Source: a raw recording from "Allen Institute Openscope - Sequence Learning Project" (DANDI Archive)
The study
Head-fixed mice on a running wheel passively watch three 2 s greyscale natural movie clips (A, B, C) while two-photon microscopy images four visual cortical areas at two depths each. It asks whether cortical neurons come to predict a learned sequence, and whether this is common to several areas.

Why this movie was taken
It is one of many recordings made before, during and after training, not chosen for its content. This is a training session (two earlier on record), 63 min in: 500 A-B-C repeats are over and clips and grey screen come in random order. Awake female mouse, 131 days, Cux2-CreERT2;Camk2a-tTA;Ai93; primary visual cortex (V1), 182 µm deep. GCaMP6f in upper-layer excitatory neurons brightens when a cell fires. Left: fluorescence, fixed contrast. Right: same field, dF/F against each pixel's clip median, 0% black to 50% white; flickering speckle is noise. 142 frames, 0-59.32 s, about 0.42 s apart, each averaging four raw frames; smoothed; motion-corrected by the authors; 1.19 µm pixels. Running speed 0 throughout. Onsets (s): A 10.8, 12.8, 16.8, 24.8, 26.8, 30.8, 36.8, 46.8, 58.8; B 4.8, 6.8, 18.8, 22.8, 44.8, 52.8; C 0.8, 2.8, 14.8, 28.8, 32.8, 42.8, 48.8, 54.8; grey -1.3, 8.8, 20.8, 34.8, 38.8, 40.8, 50.8, 56.8.

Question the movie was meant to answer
Which cells, if any, change in brightness, when, and is there any relation to the clips or grey screen?

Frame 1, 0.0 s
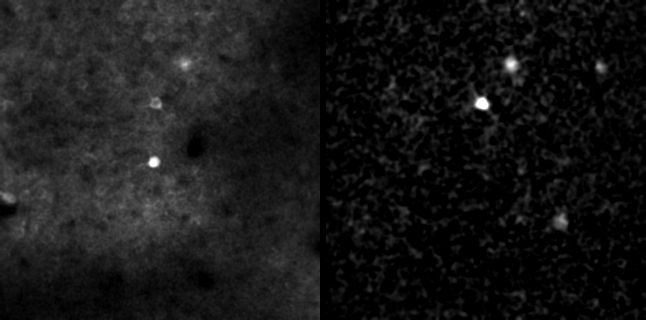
This is layer 2/3 of primary visual cortex in an awake, stationary mouse. Its excitatory pyramidal neurons receive thalamic input relayed largely through layer 4, along with local, higher-area and state-related signals. When such a neuron spikes, calcium enters through voltage-gated channels and binds GCaMP6f, which brightens within tens to hundreds of milliseconds and fades over roughly a second after a burst. Firing here is typically sparse. The random order of clips and grey now breaks the trained A-B-C sequence, so it can test whether a cell follows a particular image, its expected position, or neither.

Grey has been on for 1.3 s, yet a few neurons are already active. The strongest is a ring-shaped soma, its dark centre consistent with a nucleus that excludes the indicator. A soma above it, a weaker one farther toward the side and another below also exceed their medians, while most of the population is quiet. Their calcium could reflect spontaneous firing, a response to grey, or the tail of earlier spikes; one frame cannot decide. The brightest soma in raw fluorescence shows no dF/F rise, so it is steadily bright, probably from high or nucleus-filling indicator, rather than newly active. The sharply dark gap is probably a blood vessel.

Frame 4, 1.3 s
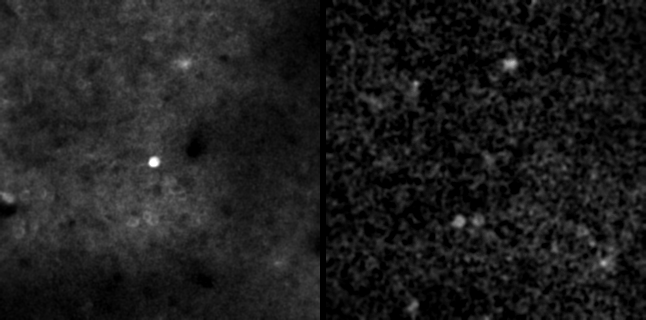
The neurons active under grey are falling quiet, and a different sparse set is starting to light up as clip C begins. The ring-shaped soma dims steadily from 0 s and is near baseline by 0.8 s, as expected if it had stopped firing and calcium was being pumped out and buffered while GCaMP6f released it. Its decline began before C, so the clip did not cause it. The side and lower cells also fade, while the soma above stays modestly raised, perhaps through continued firing.

By 1.3 s, about half a second into C, two neighbouring somata below the steadily bright cell show rings of raised calcium, one already faint at 0.8 s, and a few weaker spots appear elsewhere. Diffuse dF/F is also slightly higher, possibly from neuropil (axons and dendrites) driven by the image, though a small brightness or focus change could look the same. The timing fits a visual response to C, but one onset cannot separate it from spontaneous firing; C returns at 2.8 s.

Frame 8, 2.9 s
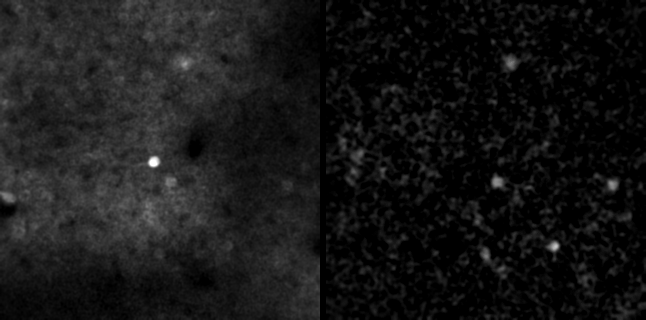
Different neurons take brief turns firing as clip C plays, so the active set changes almost every half second. The pair that lit early fades by 1.7 s and is gone by 2.1 s. Two somata in the upper part of the field then peak at 2.1 s, 1.3 s into C: one, already rising at 1.7 s, is almost dark by 2.5 s, while the other decays more slowly. A lower cell stays strong through 2.1 and 2.5 s, joined by a neighbour at 2.5 s.

Such short transients suggest small bursts. The relay fits neurons tuned to successive image features in their receptive fields, though unrelated spontaneous firing could look similar. The uppermost cell, active since grey, brightens at 1.7 s but never falls silent, so it is less clip-locked.

C restarts at 2.8 s. The somata new at 2.9 s, including one beside the steadily bright cell, appear too close to the switch to assign to either showing. If C drives this order, the pair should reappear near 3.3 s and the upper two near 4.1 s.

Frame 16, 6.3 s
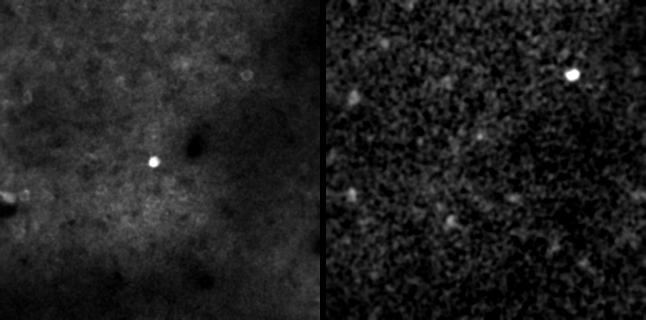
One neuron now gives the first hint of firing locked to a clip. The soma beside the steadily bright cell, which I left unassigned at 2.9 s, is nearly dark by 3.4 s, returns at 4.6 s and peaks at 5.0 s. Both episodes fall roughly 1.8-2.2 s after a C onset, and the second begins before B, so B cannot have started it. It may be tuned to a feature late in C; two repeats could still be coincidence.

The rest of the predicted order fares unevenly. No bright pair returns at 3.4 s and one of the two upper somata stays dark, but the other, the one that rose first, brightens again at 3.8 s, 1.0 s into C, at about half its earlier dF/F. A soma at the top edge also fires 0.9-1.0 s into both showings, at 1.7 and 3.8 s. Responses of layer 2/3 cells to movie clips come as sparse episodes that are well timed but vary in size between trials [PMC8397750], so a partial repeat keeps the relay idea alive.

A strong group is active at 5.0 s, including a soma in the upper corner already faint at 4.6 s. By 5.9 s most are quiet. During B, one upper soma lights at 5.9 s, then a neighbour flares strongly as a ring at 6.3 s. B returns at 6.8 s, so that neighbour should repeat near 8.3 s if image-driven.

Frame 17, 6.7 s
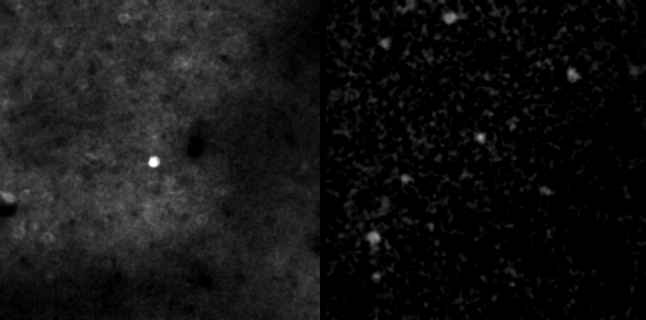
The neuron that flared has probably stopped firing, and another sparse set is active 1.9 s into B. Its dF/F drops from saturated to a modest glow in about 0.4 s, quick enough for a brief burst followed by calcium clearance and release from GCaMP6f. Several weaker cells on the opposite side also fade.

Two newly active somata stand out, one near the upper edge and one in the lower part of the field; both now show as rings in raw fluorescence, as expected for cytoplasmic indicator. A small soma above the steadily bright cell was already faint at 6.3 s and has strengthened, so its activity is building. All precede the 6.8 s B onset, so the repeat did not trigger them. If late-B features drive them, they should return near 8.7 s, just before grey.

Diffuse dF/F also falls across the field, perhaps from quieter neuropil, though a slight focus change could do the same.

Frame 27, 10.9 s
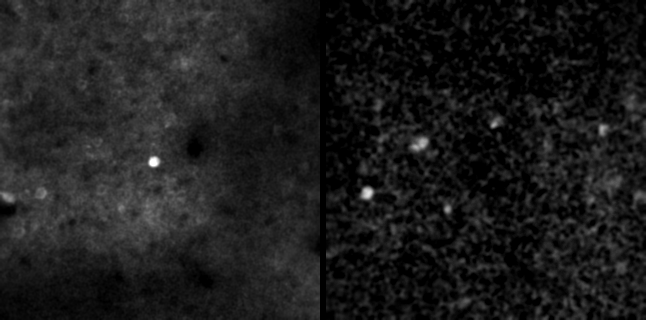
One neuron now fires at the same late point in B twice, a good candidate for a clip-linked response. The lower soma active at 6.7 s is weaker at 7.6 s and dark by 8.0 s, then rises at 8.4 s and by 8.8 s flares far more strongly, about 2 s into the second B, as predicted. Grey starts at 8.8 s, but both rises preceded it, so late-B content explains them better than grey. Two repeats may still be coincidence. The ring-shaped upper neuron, due near 8.3 s, returns at 8.4 s but only at about 13% dF/F, and the neighbour that led it at 5.9 s stays dark, so this immediate repeat of B drives them much less. The upper-edge soma instead peaks at 7.1 s, early in B, and it and the small cell above the steadily bright one are at most faint at 8.8 s.

Under grey the population becomes nearly silent. At 9.7 s that lower soma keeps only a faint residue, consistent with calcium clearance after a burst.

By 10.9 s a new scattered set is active, and diffuse dF/F rises, mainly away from the upper field. Clip A has barely begun, so these cells may respond to A or have fired in late grey, and a focus change could mimic the diffuse rise. One lower soma also lit at 7.6 s, during B, and was faintly active at 10.5 s, still in grey, so it is not A-specific.

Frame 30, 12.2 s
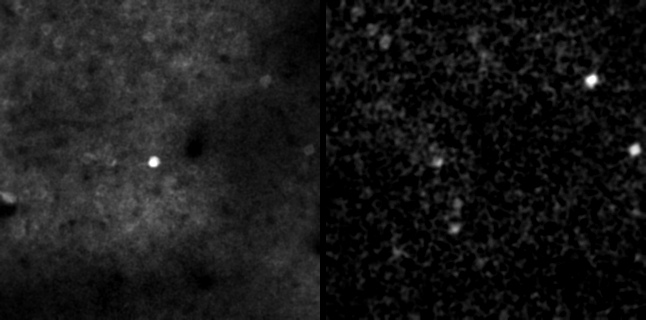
Clip A is accompanied by a rapid relay of firing across the population, with different neurons bursting 0.6, 1.0 and 1.4 s in. The side soma already lit at 10.9 s peaks at 11.4 s, then drops sharply. It rose so close to A's onset that late-grey firing remains possible. An upper soma flares at 11.4 s and fades over the next two frames. By 11.8 s a neighbour joins it and a lower cell peaks, having been faint at 11.4 s. At 12.2 s these are weak or silent, while two somata on the opposite side of the field are strong, one of them faintly visible at 11.8 s.

Diffuse dF/F spreads into the upper field at 11.4 s, then falls by 12.2 s. Neuropil driven by the switch from grey to image could do this, as could a brief focus shift.

These later cells rose during A, but this is its first showing here. A returns at 12.8 s, so image-driven cells should repeat: the upper soma near 13.4 s, the lower near 13.8 s and the opposite pair near 14.2 s.

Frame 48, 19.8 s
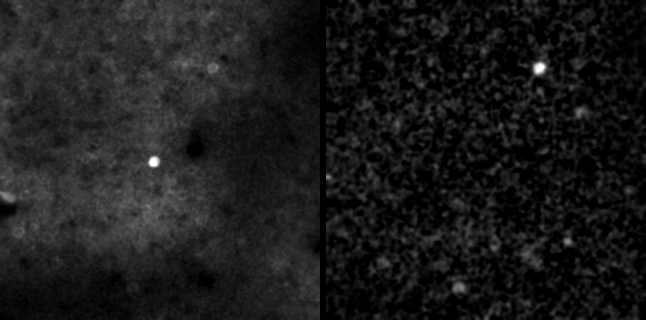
Small groups keep taking turns, and two neurons now hint at firing tied to fixed points in a clip. The soma near the top edge that flared at 11.4 s is the same one that bursts at 13.5 s, 0.6 and 0.7 s into successive showings of A. In the third A it rises only weakly at 17.6 s, 0.9 s in, then saturates at 18.5 s, near the end of the clip, and it had also fired at 7.1 s, early in B. Early-A content may drive it, but other inputs, or spontaneous firing, clearly excite it too. A weaker soma at the side is raised at 13.5 and 17.2 s, but it is active again at 18.1 s, so its early-A link is weaker.

During C, four somata are strong at 16.0 s. Two of them, an upper and a lower one, also fired together 1.3 s into the first C and now repeat 1.2 s in; the upper one had returned 1.0 s into the second C as well, so mid-C content probably excites it. Another soma saturates at 16.4 s as these fade. The lower cell beneath the steadily bright one was also active during A, so it is not C-specific.

At 19.8 s, 1.0 s into B, another upper soma fires strongly. A weak lower soma was already faint before B, so B did not start it. The late-B neuron should return near 20.8 s.

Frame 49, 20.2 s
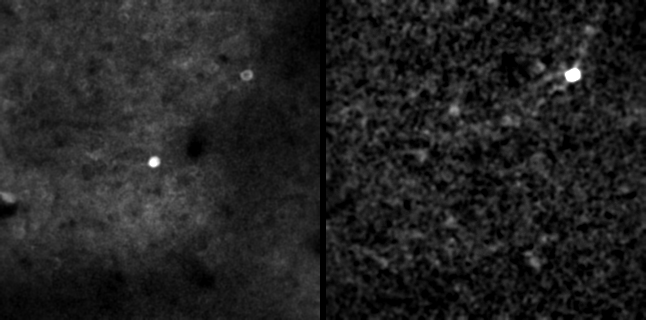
Two upper neurons fire in quick succession during B, and this pair may be repeating an earlier order. The soma strong at 19.8 s falls to a faint residue within 0.4 s, as after a brief burst, while a near neighbour, not visible then, saturates in dF/F at 20.2 s and shows as a ring in raw fluorescence. Thin raised streaks run out from it, probably proximal dendrites where back-propagating spikes let calcium in, so the burst was probably strong.

An upper soma followed by a flaring ring-shaped neighbour also appeared at 5.9 and 6.3 s, 1.1 and 1.5 s into B; now the delays are 1.0 and 1.4 s. If these are the same cells, mid-B features may drive them in turn, though chance remains possible. B at 22.8 s should then bring them back near 23.8 and 24.2 s.

The weak lower soma has gone dark, and the late-B neuron is still silent, ahead of its expected time.

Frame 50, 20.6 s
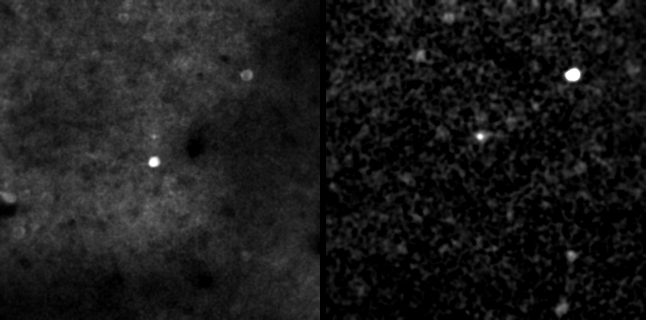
Late in B, part of the group seen late in the first B fires again. At 20.6 s, 1.8 s into the clip, the small cell above the steadily bright one brightens abruptly from nothing visible at 20.2 s, at the same place where it was active at 6.3-6.7 s, 1.5-1.9 s into the first B. The upper-edge soma that was active then is weakly raised too. Late-B content may recruit both, though they were at most faint at 8.8 s, so any response is unreliable. The strong late-B neuron of 8.8 s does not join: its position is dark. Two other somata light on the opposite side of the lower field, one of which was also weakly raised at 8.4 s, 1.6 s into the second B. All precede grey at 20.8 s.

The small cell's signal is compact with faint lateral extensions, and in raw fluorescence it is a tiny dot rather than a ring, so it is probably a thick dendrite crossing the plane, or the edge of a soma.

The ring-shaped upper neuron stays saturated, unlike its rapid drop at 6.7 s, suggesting a longer burst. The streaks around it fade, perhaps because thin dendrites clear calcium faster, although a slight focus change, hinted at by the lower diffuse dF/F, could also hide them.

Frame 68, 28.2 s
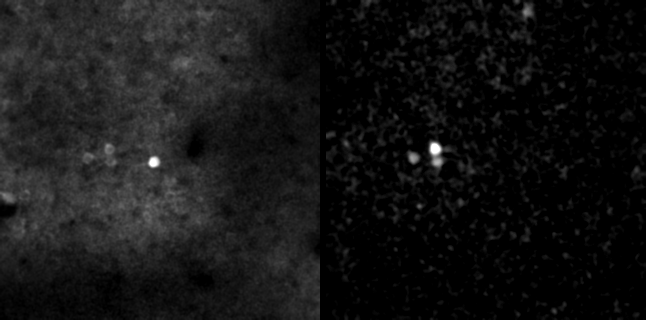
Two neurons now follow clip B convincingly, in the same order as before. The upper soma that leads rises at 23.6 s and saturates at 24.0 s, 1.2 s into B; the ring-shaped soma, dark at 21.9 s in grey and at 23.1 s, begins to rise at 24.0 s and saturates at 24.4 s, 1.6 s in, close to the predicted times. A thin streak runs out from it once more, probably a proximal dendrite filling with calcium. The compact signal above the steadily bright cell and a lower soma are active with it, as at 20.6 s, though the former is weaker, while the strong late-B neuron of 8.8 s again stays dark. Co-activation at similar phases favours mid-to-late B content recruiting a partly reliable group. Grey preceded this showing, so learned A-B-C order is unnecessary.

Grey again nearly silences somata and lowers diffuse dF/F, consistent with lost visual drive to neuropil.

During A, the early-A upper soma fires at 25.6 s, 0.9 s in, together with the upper-corner soma that also accompanied it at 13.5 s, but neither fires early in the A that follows at once. At 28.2 s, 1.4 s into this second A, three adjacent neurons light together. The strongest had also fired 1.3 s into the A before, at 26.1 s, and another was moderately active 1.4 s into A at 12.2 s, so mid-A content may recruit part of this cluster.

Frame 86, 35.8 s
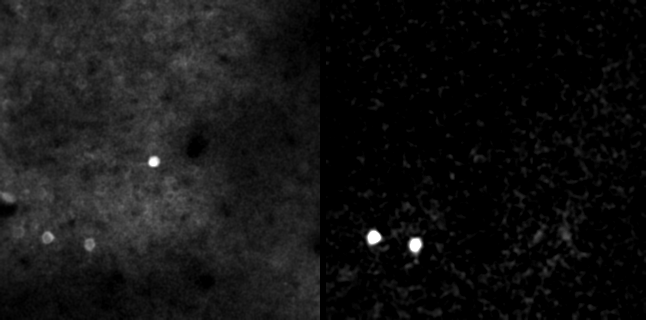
Two neighbouring lower neurons burst strongly in grey, an exception to the near-silence I described for grey. The outer one shows no signal at 34.5 s but is already strong at 34.9 s, just 0.1 s after grey replaces C; it is the same cell that fired late in B at 8.8 s, so it is not B-specific. The inner one joins at 35.3 s, and by 35.8 s both saturate in dF/F and show raw rings. The other somata are dark and diffuse dF/F has dropped, so a brightness change cannot explain them. They may respond to image offset, share a spontaneous burst, or signal that A, the trained successor of C, failed to come; the outer cell rose so early that firing begun at the very end of C is also possible. Grey at 38.8 s follows A, whereas at 50.8 and 56.8 s it again follows C, which can help separate these.

C itself recruits a familiar order. The mid-C upper soma saturates at 29.9 s, 1.1 s in, and another soma at the side follows at 30.3 s, as they did at 16.0 and 16.4 s. The mid-C soma is weakly raised again at 34.1 s, 1.3 s into the next C.

The trio is not reliably tied to A: it is dark by 29.4 s and at most faint 1.2-1.6 s into the next A. Its outermost member fires again at 34.5 s, 1.7 s into C, so that cell is not A-specific. A compact spot, probably a dendrite, lights at 30.7 s, late in C, and is gone by 32.0 s.

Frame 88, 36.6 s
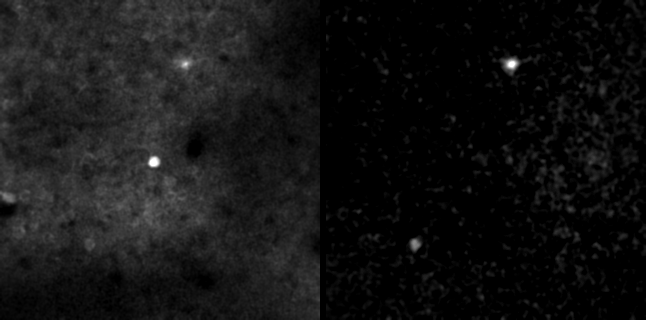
Firing during grey passes from the lower pair to a third neuron, so activity continues without any clip. The outer soma of the pair, which had lit about 0.4 s earlier than its neighbour, falls from saturated to modest dF/F within 0.4 s and is dark by 36.6 s. The neighbour stays saturated at 36.2 s and only then fades, so the two bursts overlap but are staggered at both ends, suggesting one cell follows the other.

At 36.2 s, 1.4 s into grey, an upper cell saturates with thin branches spreading from it, not visible at 35.8 s. They are probably dendrites filled with calcium by a strong burst. By 36.6 s the branches have mostly faded while the centre stays bright, as expected if thin processes clear calcium faster, though a slight focus change could contribute.

This is the upper cell that stayed raised from grey through both C showings in the first four seconds, not the small cell active late in B, which lies close to the steadily bright soma. It has now been active in grey and in C, so it is not clip-specific. A starts only at 36.8 s, so it cannot be the cause; a delayed response to C's offset or spontaneous firing remains possible.

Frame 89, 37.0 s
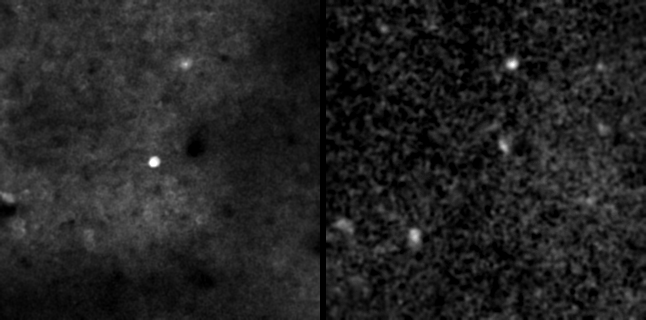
The network appears to shift out of its grey-screen state as clip A begins: within about 0.2 s of onset, tissue fluorescence rises by roughly 9% above its median over most of the field and several neurons light weakly. Diffuse dF/F also rose with scattered somata at 10.9 s, just after the earlier grey-to-A switch. Visual drive reaches V1 in under 0.1 s, and neuropil in this layer responds to images more reliably than nearby somata do [PMC5519560], so onset-driven neuropil calcium is plausible, though a brightness change could also contribute.

A soma near the lower side edge is raised and shows faintly in raw fluorescence, and a weaker one appears on the opposite side. A patch beside the blood vessel also brightens; the tissue holds still to within a fraction of a micrometre, so it is probably a neuron or dendrite rather than movement of the vessel edge, and the same spot was lit at 29.0 s. Where the lower neuron had fired in grey, the signal is now centred about 10 µm away, so an adjacent cell has begun firing as the first fades.

The branched upper cell keeps a bright centre but has lost its branches, consistent with its burst decaying. It began before A.

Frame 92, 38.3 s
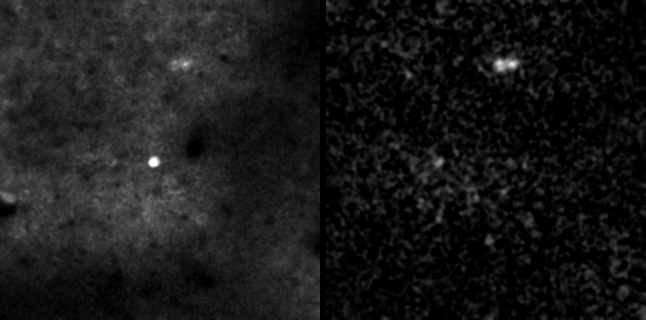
Clip A again brings a relay of brief bursts, while the upper site active since grey is joined by a close neighbour. The upper-corner soma on the far side flares at 37.4 s, 0.6 s into A, and is faint by 37.9 s; it also fired early in A at 13.5 and 25.6 s, though early in both first B showings too. The early-A soma near the top edge responds only weakly at 37.4 s. Then a lower soma near the vessel side becomes strong at 37.9 s with a raw ring and is almost gone at 38.3 s. If A drives them, they should return near 47.4 and 47.9 s. The cell beside the inner grey neuron strengthens at 37.4 s and vanishes by 37.9 s. One member of the trio is moderately raised at 38.3 s, 1.5 s into A, the phase at which it fired at 12.2 and 28.2 s.

Beside the branched cell, a second compact spot appears at 37.9 s and strengthens by 38.3 s as the first recovers from a dip. This is probably an adjacent neuron, or a thick dendrite of the same one; the original spot has outlasted grey, so renewed spiking is likely.

Diffuse dF/F stays raised until 37.9 s, then drops by 38.3 s, 1.5 s into A. It also fell 1.4 s into A after the earlier grey, favouring A-driven neuropil.

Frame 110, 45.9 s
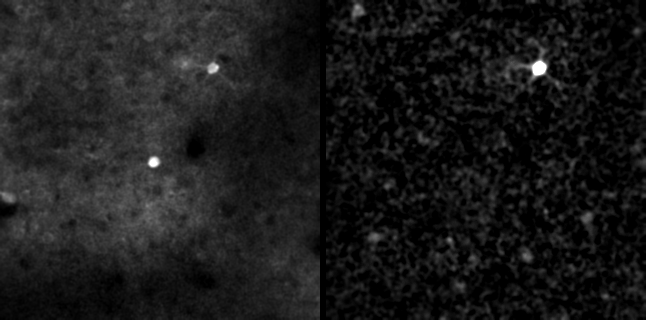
The network falls almost silent when grey replaces A, then regains activity before any clip returns. By 39.5 s the upper pair has faded and diffuse dF/F has collapsed, and the lower pair from the earlier grey does not burst at any point in these two grey periods. Single neurons then fire: at 40.8 s the ring-shaped soma that was active in the opening grey, and at 42.1 s one beside the steadily bright cell, with a probable dendrite. This last is a different neuron from the late-C candidate, which lies farther away and stays dark both here and at 44.6 s, late in C, so that candidate misses another showing.

Diffuse dF/F has also recovered by 42.1 s, more than 3 s after the last clip, so grey lowers it only for a time; internal state or a slow return of spontaneous firing could restore it.

In C, the 40.8 s soma is active again, the mid-C upper soma is moderately raised at 44.2 s, 1.4 s in, and the upper grey site returns at 44.6 s. From 45.4 s the leader of the mid-B pair rises, and at 45.9 s, 1.1 s into B, it saturates with branching dendrites, as at 5.9, 19.8 and 24.0 s. Its ring-shaped neighbour should follow near 46.3 s.

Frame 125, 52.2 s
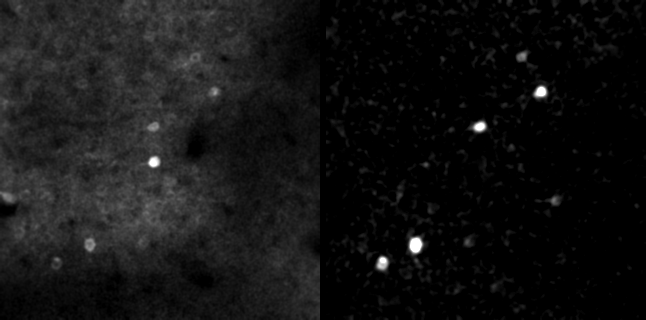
A neuron that burst after C gave way to grey does so again, but mostly in new company. Nearly all somata are quiet and diffuse dF/F has collapsed at 51.3 s, 0.5 s into grey. At 51.7 s the inner cell of the earlier lower pair saturates with branching dendrites, and by 52.2 s it is joined by a different lower neighbour, by a soma just above the steadily bright cell and by another upper soma. The outer cell of the earlier pair and the branched upper cell of 36.2 s are absent, and this soma is a separate structure, about 11 µm from the compact spot active late in B. The inner cell did not burst in grey after A, B or grey, which favours a delayed response to C's offset, or to the missing A that training had placed next. Omission alone looks less likely, since the cell stayed dark when B replaced A after C at 44.8 s. Two episodes could still be coincidence; grey at 56.8 s should bring it back near 57.3-57.7 s.

Earlier, the mid-B relay completes: the ring-shaped follower saturates at 46.3 s, 1.5 s into B, with dendritic streaks, 0.4 s after its leader peaked, and the compact late-B spot is weakly active at 46.7 s. During A neither cell predicted for 47.4-47.9 s appears, so their A links weaken. The mid-C soma is moderately raised at 50.1 s, 1.3 s into C. Two edge somata at 48.8 s are too early for C.

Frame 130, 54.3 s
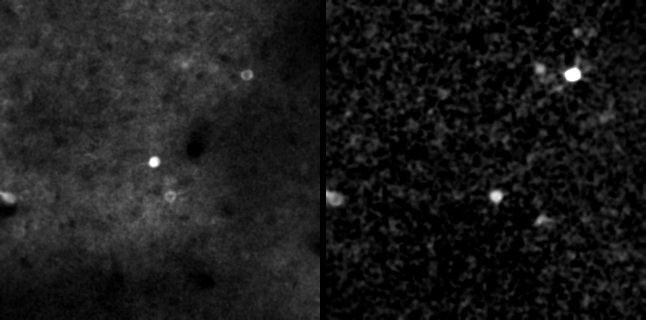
The two-neuron relay in mid-B returns, making it the strongest evidence here for clip-driven firing. An upper soma saturates in dF/F at 53.9 s, 1.1 s into B, then drops to a modest residue by 54.3 s as its ring-shaped neighbour saturates. The order and delays match those at 5.9/6.3, 19.8/20.2, 24.0/24.4 and 45.9/46.3 s, so the full relay has appeared in five of six B showings; only the second of two back-to-back showings, from 6.8 s, gave a weak follower without its leader. Those showings followed C, A or grey, so successive features within B probably drive each cell, whatever came before.

The post-C grey group shuts down first. The small soma is almost gone by 52.6 s, and the newly recruited lower neighbour also fades early, while the inner cell dips and rebrightens at 53.0 s, just after B begins, probably with further spikes. By 53.4 s somata are nearly silent, so the relay arises from quiet.

Diffuse dF/F rises from 53.9 s, consistent with driven neuropil. A ring-shaped soma below the steadily bright cell fires at 54.3 s, before C; it is a close neighbour of the late-C candidate, not that cell, so it neither supports nor weakens the C link.

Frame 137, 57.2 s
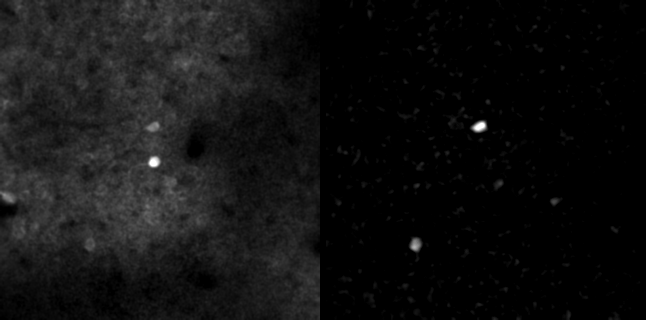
The network falls nearly silent as clip C replaces B, then recovers later in C, so near-silence and low diffuse dF/F, though usual in grey, are not confined to it. The mid-B follower stays saturated at 54.7 s, when a soma near the vessel fires before C and the lower soma that accompanied late B at 20.6 and 24.4 s is active again. By 55.1 s most signals are faint and diffuse dF/F has collapsed. Reduced drive, inhibition or internal state could cause this.

At 56.4 s, 1.6 s into C, the side soma saturates that also fired 1.5-1.6 s into C at 16.4 and 30.3 s, so a later-C feature may excite it, although the mid-C soma that led it before is quiet this time. The soma just above the steadily bright cell is saturated too and persists at 57.2 s. It had fired in grey at 52.2 s but here precedes grey, so C's offset is not needed for this cell. A weaker soma beside the steadily bright cell at 56.8 s, 2.0 s into C, is the late-C candidate, returning after several misses.

Under grey, the inner cell of the post-C lower group lights at 57.2 s, 0.4 s in and close to its predicted time. It has now fired within about 1 s of grey onset in all three sampled greys that follow C, more weakly here, and in none of the four that follow A, B or grey.

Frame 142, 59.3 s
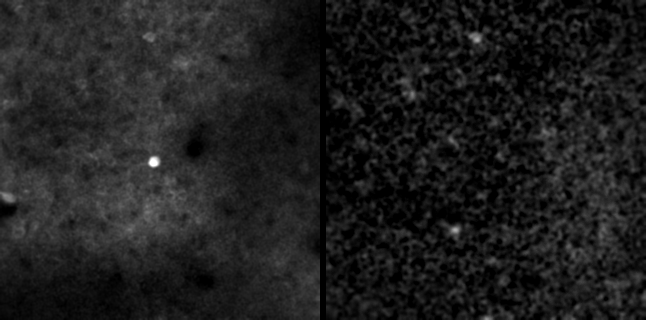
Grey again quiets the population within a second, and A then reawakens it. The soma just above the steadily bright cell falls from saturated to a trace by 57.6 s, and the inner post-C neuron nearly vanishes with it. At 58.1 s, 1.3 s into grey, no soma is clearly active. Of the group that fired after C in earlier greys, only the inner neuron has repeated in all three; its companions changed each time. That makes it a candidate for an offset or omission signal, but three weakly matched events among so many cells could be chance.

Diffuse dF/F then recovers, starting on the vessel side at 58.5 s, just before A, and spreading by 59.3 s. A may add neuropil drive, but state could have started the rise, and frame averaging blurs its onset. Weak somata appear at 58.9 s. At 59.3 s, 0.5 s into A, the early-A soma near the top edge lights again, now in seven of nine showings if weak responses count, and a lower soma that peaked 1.0 s into A at 11.8 s is raised too.

Across the minute, the mid-B pair is the most convincing clip link, with late-B, mid-C and early-A cells as less reliable ones; many other bursts are sparse and variable, and none shows a clear dependence on learned order.

